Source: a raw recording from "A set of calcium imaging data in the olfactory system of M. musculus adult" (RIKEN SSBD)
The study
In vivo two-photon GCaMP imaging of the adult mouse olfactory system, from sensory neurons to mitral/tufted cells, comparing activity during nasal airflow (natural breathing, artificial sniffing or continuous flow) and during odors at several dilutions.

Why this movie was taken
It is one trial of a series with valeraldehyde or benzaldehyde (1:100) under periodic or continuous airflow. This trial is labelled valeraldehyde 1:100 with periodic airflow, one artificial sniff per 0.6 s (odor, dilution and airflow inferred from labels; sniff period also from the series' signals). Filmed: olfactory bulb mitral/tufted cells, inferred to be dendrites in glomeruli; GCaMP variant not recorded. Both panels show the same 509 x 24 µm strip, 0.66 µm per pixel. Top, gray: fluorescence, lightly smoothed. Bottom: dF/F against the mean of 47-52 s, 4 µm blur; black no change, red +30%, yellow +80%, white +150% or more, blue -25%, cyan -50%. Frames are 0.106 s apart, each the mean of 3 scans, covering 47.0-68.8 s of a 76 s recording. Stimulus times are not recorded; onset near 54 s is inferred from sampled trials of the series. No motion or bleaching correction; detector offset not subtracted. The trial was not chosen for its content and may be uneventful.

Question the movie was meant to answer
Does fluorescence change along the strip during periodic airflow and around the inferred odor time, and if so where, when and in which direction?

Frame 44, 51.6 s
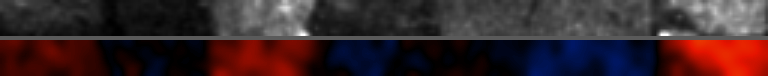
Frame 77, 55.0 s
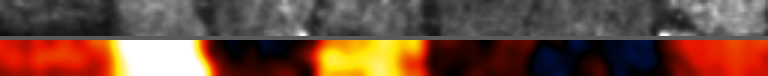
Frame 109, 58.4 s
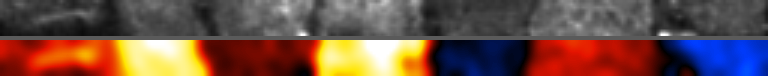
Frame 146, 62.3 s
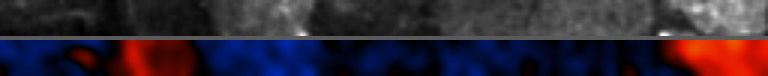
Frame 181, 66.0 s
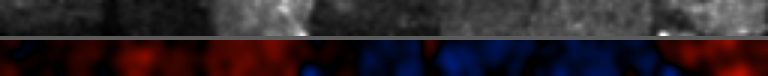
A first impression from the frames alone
Odor reversibly shrinks the airflow response of the end tufts, with a one-sniff delay at onset and almost no delay at offset. Seen: at the first odor sniff (55.0 s) the end tufts still reach their usual +30% while one dim glomerulus is already past +150%. From 55.7 s their peaks are only about +10%, and at 58.4 s their trough is near -25%. Per the notes they are back near +30% at 61.1 s, on the first sniff without bursts, while the early strong responder is still raised. Established: lateral inhibition between glomeruli and odorant antagonism at receptors both occur. Inference: inhibition recruited by the first burst could arrive too late to cut the early end-tuft peak. It must then persist between sniffs, yet end within about 0.6 s of the last burst. Antagonism at the sensory neurons fits a fast return equally well. The on/off timing is a useful constraint on mechanism.

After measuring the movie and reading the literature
Odor weakens a smell-bulb patch's airflow rhythm
In all three trials with rhythmic air puffs, an odor weakened one mouse smell-bulb patch's pulsing to those puffs: in both trials with one odor the normal rhythm returned with the first odor-free puff, while in the single trial with another odor it was almost gone and stayed gone for about seven seconds.

What decides the cause was not tested: no sensory-axon signal, no drug, no dose series and no flow trace. The measurements below establish an effect in one glomerulus, probably in one animal.

The glomerulus at the right end of the strip brightens with each artificial sniff of plain air. During odor this rhythm shrinks in 3 of 3 periodic-airflow trials. In the main movie peaks fall from +39% to +14%, in 9 of 9 sniffs after the first, and return to +45%. In the second valeraldehyde trial they go 37 -> 3.5 -> 47%. In the one benzaldehyde trial the swing nearly vanishes. The loss fills the glomerulus and spares tissue just to its left; motion, saturation and the averaging of three scans do not explain it.

The reader's timing holds for valeraldehyde. In 2 of 2 trials the first odor sniff keeps its height, and the first odor-free sniff is normal. Two points qualify this. The first odor sniff arrives 50-55 ms early, outside the -5 to +10 ms range of pre-odor sniffs, and under continuous airflow 3 of 3 trials show a brief transient here at odor onset. The first peak may therefore include odor- or valve-driven activity and is not a clean measure of airflow alone. And fast recovery is not general: after benzaldehyde the glomerulus stays flat for about seven seconds, with one returning pulse near the movie's end, while the mid glomerulus still follows the airflow, at reduced swing.

I lean slightly toward reduced drive from the sensory neurons (about 45%), because of the onset transients, the long benzaldehyde loss and published pairing of suppressed calcium with reduced glutamate. Inhibition inside the bulb (about 40%) fits the valeraldehyde timing better: full first sniff, smaller later ones, normal when bursts stop. Against my lean, the end level does not fall under continuous valeraldehyde airflow. A changed air pulse (about 10%) is not excluded: the early first sniff could come from a valve, though in 2 of 2 valeraldehyde trials the mid glomerulus keeps its swing during odor. The two odors may act differently.

The likely source paper (Iwata et al. 2017) could not be opened and may plot these trials. The nearest paper opened, PMC8059884, shows suppressive and biphasic odor responses with matched glutamate, but in the passages read not odor against an airflow-locked response. What remains new is that comparison and its odor-dependent recovery, in one glomerulus: a new case of a known kind. The best next test is sensory-axon calcium or glutamate here with recorded nasal pressure.

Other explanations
1) Inhibition inside the bulb, about 40%. FOR: in 2 of 2 valeraldehyde trials the first sniff is full height, later ones shrink, and the response is normal once bursts stop, as expected if the first burst recruits inhibition. Suppressive mitral/tufted responses persist under GABA-B block, which leaves other inhibitory routes open. AGAINST: in the benzaldehyde trial the loss outlasts the responders' bursts by seconds. Not tested: GABA block.
2) Odor delivery changes the air pulse or pressure, about 10%. FOR: the first odor sniff comes 50-55 ms early and onset transients appear under continuous flow, as a valve switch might give; in 1 of 3 continuous trials (42) the end tuft leads the strong responders by about 0.2 s (not in 44 or 45); after odor the mid swing is itself lower (44-46 -> 31 in movie 46, recovering to about 40). AGAINST: in 2 of 2 valeraldehyde trials the mid swing is unchanged during odor (44-46 and 35-39) while the end swing falls. The mid glomerulus also responds to odor, so it is an imperfect flow monitor. No flow trace exists.
3) Motion, focus, bleaching, saturation or shared light, under 5%. AGAINST: reversible, confined to one glomerulus, negligible shifts. No calcium-independent channel exists, so this rests on neighbors.

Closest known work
Nearest opened: PMC8059884. Same: suppressive and biphasic odor responses at mitral/tufted dendrites, suppressed calcium paired with reduced glutamate. Differs: the passages read do not treat odor reducing an airflow-locked response, nor its on/off timing by odor. That is what is left as new, for one glomerulus.
PMC7335155 (opened): antagonism in sensory neurons; odor-odor mixtures, not odor against airflow. Cites Inagaki et al. 2020, not opened.
PMC8578712 (opened): suppressive mitral/tufted responses persist under GABA-B block; no airflow response.
PMC6597857 (opened): artificial inhalation, clean-air responses and odor suppression at 0.25 Hz.
PMC3027679 (opened): airflow alone patterns mitral/tufted cells in rat.
PMC13116878 (opened): basal glomerular activity partly airflow-driven, permitting graded decreases to odor.
PMC4585128 (opened): odor habituation attributed to sensory neurons; 30 s exposure.
PMC7378796 (opened): sniff-locking without odor.
PMC7443284 (tried): not in the open collection.

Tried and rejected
My own first reading, that suppression starts within the first valeraldehyde sniff: withdrawn. A 50-55 ms advance of the normal waveform explains the residuals in 2 of 2 trials.
Trough near -25% as an odor effect: rejected; pre-odor troughs average -31%.
Near-instant offset as a general rule: rejected by the one benzaldehyde trial.
End tuft leading all responders at odor onset: seen in only 1 of 3 continuous trials.
Motion or global dimming: rejected.
Sustained fall under continuous valeraldehyde airflow: not found; the level rises after odor.
Averaging: each frame is the mean of 3 scans (about 5.6 frames per sniff), which can clip peaks, but sine fits over two sniffs agree (52-56 -> 38-46 in movie 46; 46-50 -> 25-34 in 47). The 4 µm blur affects only the color panel, which I did not use for these measurements.
Script errors fixed in 21 and 32.

